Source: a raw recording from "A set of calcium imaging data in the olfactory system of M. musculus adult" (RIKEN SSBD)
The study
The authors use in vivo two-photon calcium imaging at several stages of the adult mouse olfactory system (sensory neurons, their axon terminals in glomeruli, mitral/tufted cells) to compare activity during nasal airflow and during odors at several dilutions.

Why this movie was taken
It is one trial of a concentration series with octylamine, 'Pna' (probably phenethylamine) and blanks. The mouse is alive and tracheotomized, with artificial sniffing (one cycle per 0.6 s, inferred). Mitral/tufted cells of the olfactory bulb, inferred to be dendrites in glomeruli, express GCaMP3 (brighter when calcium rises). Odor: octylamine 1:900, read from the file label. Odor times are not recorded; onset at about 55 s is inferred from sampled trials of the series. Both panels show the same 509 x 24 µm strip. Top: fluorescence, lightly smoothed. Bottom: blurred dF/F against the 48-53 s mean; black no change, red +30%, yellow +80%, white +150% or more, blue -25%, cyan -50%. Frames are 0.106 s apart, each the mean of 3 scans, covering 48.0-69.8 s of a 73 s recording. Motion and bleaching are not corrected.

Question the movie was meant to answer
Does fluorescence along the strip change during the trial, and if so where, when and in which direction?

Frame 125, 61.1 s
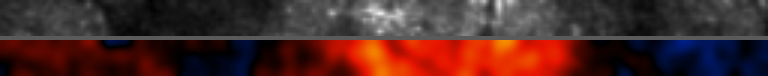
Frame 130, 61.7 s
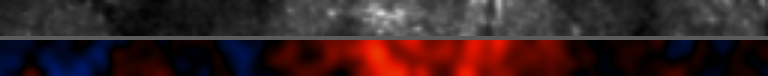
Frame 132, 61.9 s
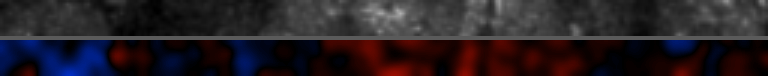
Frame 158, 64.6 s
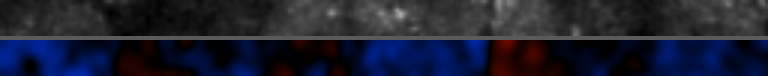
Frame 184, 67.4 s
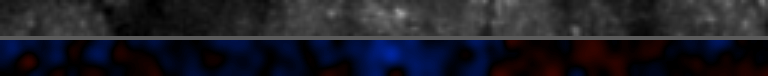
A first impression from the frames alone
Airflow beat selectively lost after odor and recovered over seconds. From the notes' measurements: the 0.6 s beat in the near end and centre shrinks from about 5-7% to about 1% after the collapse, while the far end keeps its beat, so sniffing continues. The near end later regains most of it. Inference: odor leaves an after-effect on how a glomerulus reports airflow, from adaptation of sensory neurons shared by odor and mechanical signals, inhibition of their terminals, or inhibition of the tufts. If adaptation crosses between the two modalities, this is directly relevant to the study's airflow-versus-odor comparison.

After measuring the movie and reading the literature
Airflow rhythm vanishes after odor, then slowly returns
In one trial, after about six seconds of octylamine, four of five odor-excited patches with a clear sniff rhythm nearly stopped following the artificial sniffs and regained it to different extents over about 8 seconds, while one unexcited patch in the same view kept its rhythm.

Untested first: there is one octylamine trial in one mouse, with no repeat, dose series, input recording or drug, so neither repeatability nor cause can be shown.

Mitral/tufted tufts in this strip pulse with each artificial sniff in clean air. After octylamine, 4 of 5 excited patches with a clear pulse nearly lost it (two adjoining ones may be a single glomerulus); 1 of 5, patch E, kept it. The single unexcited patch kept it (1 of 1). Ratios to the pre-odor pulse just after odor are 0.13±0.06 in the near end, 0.18±0.04 and 0.09±0.06 in the centre, 0.12±0.10 in a dim patch, against 0.82±0.19 in E and 0.81±0.07 in the far end. Loss takes about one cycle after the last odor pulse. The far end's pulse and phase show that sniffing continued.

By 68-70 s the near end is at 0.87, normal for other trials at that time, while the centre is at 0.51-0.54, still below them. Full recovery was not seen; the excerpt ends first. None of 956 overlapping comparison windows fell below 0.58. Frame averaging removes 5% of the pulse everywhere; clipping and lateral motion are negligible.

The loss follows excitation only loosely. Patch A was strongly driven but its weak pulse was 0.87±0.25 straight afterwards. The dim patch was excited only early, yet lost its pulse. Pna partly removed that patch's pulse in 2 of 3 trials, but not at the highest concentration (0.38, 0.43 and 0.85). No other movie showed near-total loss (0 of 4).

Cause is inference. I favour reduced sensory input after strong odor (0.50): in the near end mean and pulse return together (r=0.97), and published glomerular habituation is peripheral. Outlasting bulbar inhibition (0.35) fits the centre better, where the mean stays low while the pulse regrows, and is not excluded. An indicator floor (0.10) may contribute. The clean-air pulse may itself be a weak odor response, which would make 'cross-modal adaptation' ordinary self-adaptation.

The probable source, Iwata et al. 2017, could not be opened; its Fig. 6/S6 may show these trials. The nearest paper I opened, PMC4585128, reports reduced odor responses for minutes after odor. What is left as new is loss and uneven return of clean-air sniff coupling over seconds, in one trial. The obvious next test is sensory-axon recordings from this dataset over repeated octylamine dilutions.

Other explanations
1. Bulbar inhibition outlasting odor (GABA-B on terminals, or inhibition of tufts), about 0.35. FOR: drop within a cycle of odor end; B's mean stays low while its beat regrows; dim patch, only briefly excited, stays at 0.86-0.90. AGAINST: A and D, beside them, do not fall clearly below baseline at 62-65 s; PMC8059884 found little evidence for suppression without reduced glutamate. Not excluded.

2. Indicator floor (calcium too low for GCaMP3), about 0.10 as main cause. FOR: low mean; near-end mean-beat line would also fit it. AGAINST: B beat regrows 1.9 to 5.4% with mean flat (0.88 to 0.85).

3. Sniffing stopped or flow changed, <0.02: far end keeps beat and phase.

4. Motion, bleaching, saturation, clipping, about 0.02; blank.

5. Averaging, projection or excerpting. Averaging 3 scans attenuates a 1.667 Hz beat by only 5%, equally everywhere, and cannot remove it from some patches. Grey-panel smoothing is spatial. Baseline normalisation and local-mean normalisation agree. The excerpt ends at 69.8 s of 73, so final recovery is not seen.

6. Meaning rather than existence: the clean-air beat may be a weak odor response, not mechanosensation. Undecidable here; then the effect is plain self-adaptation.

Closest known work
Nearest opened: PMC4585128 (Ogg 2015; passages). GCaMP2 glomerular signals in anesthetized mice; after 30 s odor, responses to odor pulses drop to about 70% at 1 min and recover by 6 min, while nerve stimulation is spared. Same: odor leaves a glomerular after-effect. Differs: tested with odor, smaller, minutes long; here clean-air sniff coupling, near-total, seconds. That readout and the patch-to-patch difference are what is left as new.
PMC8059884 (Moran 2021; passages): M/T suppression often with glutamate below baseline; possible OSN adaptation or receptor inhibition. Differs: mainly during odor.
PMC7378796 (passages): sniff-locked OSN and M/T calcium; no after-odor loss in passages read.
PMC3610170 (passages): sniff-triggered M/T GCaMP2; same.
PMC4672005 (passages): M/T adaptation resembles 3-10-fold lower concentration, within odor.
PMC9354957 (passages): OSN imaging method; no test of this.
Not openable, leads only: Patterson 2013 PMC3761593, Lecoq 2009 PMC6666444, Connelly 2015 PMC4299258.

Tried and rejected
Could not run: repeat octylamine trial, octylamine dose, input-side recording, GABA-B block, axial-focus check, mechanical-versus-odor origin of the beat.
Came out against the reader or me: a general 'more excitation, more loss' rule fails. Across 12-pixel bins r=-0.68 (octylamine), -0.24, -0.56, -0.51 (Pna 100, 2700, 900), +0.22 (blank), but E and A kept their beats and Pna loss is not dose-ordered. The reader's refuter, loss in an unexcited glomerulus, is nearly met by the dim patch (late odor dF/F -2%), though it was transiently excited (+45% early). The far end itself falls to about 0.8, as it does in other movies including the blank (0.61-0.84 in the first window), so it is 'kept', not 'unchanged'. Near-end late value 0.87 lies within the other trials (0.77-0.98), so it is back to normal for its time; B and C (0.54, 0.51) remain below theirs (0.76-0.97, 0.74-0.83).
D's apparent post-odor gain also occurs late in the blank (about 2-fold), so I do not claim it.
Rejected: sniff failure, motion, clipping, saturation, repeated frames, drift. The same fit finds the beat in the far end in the same window.

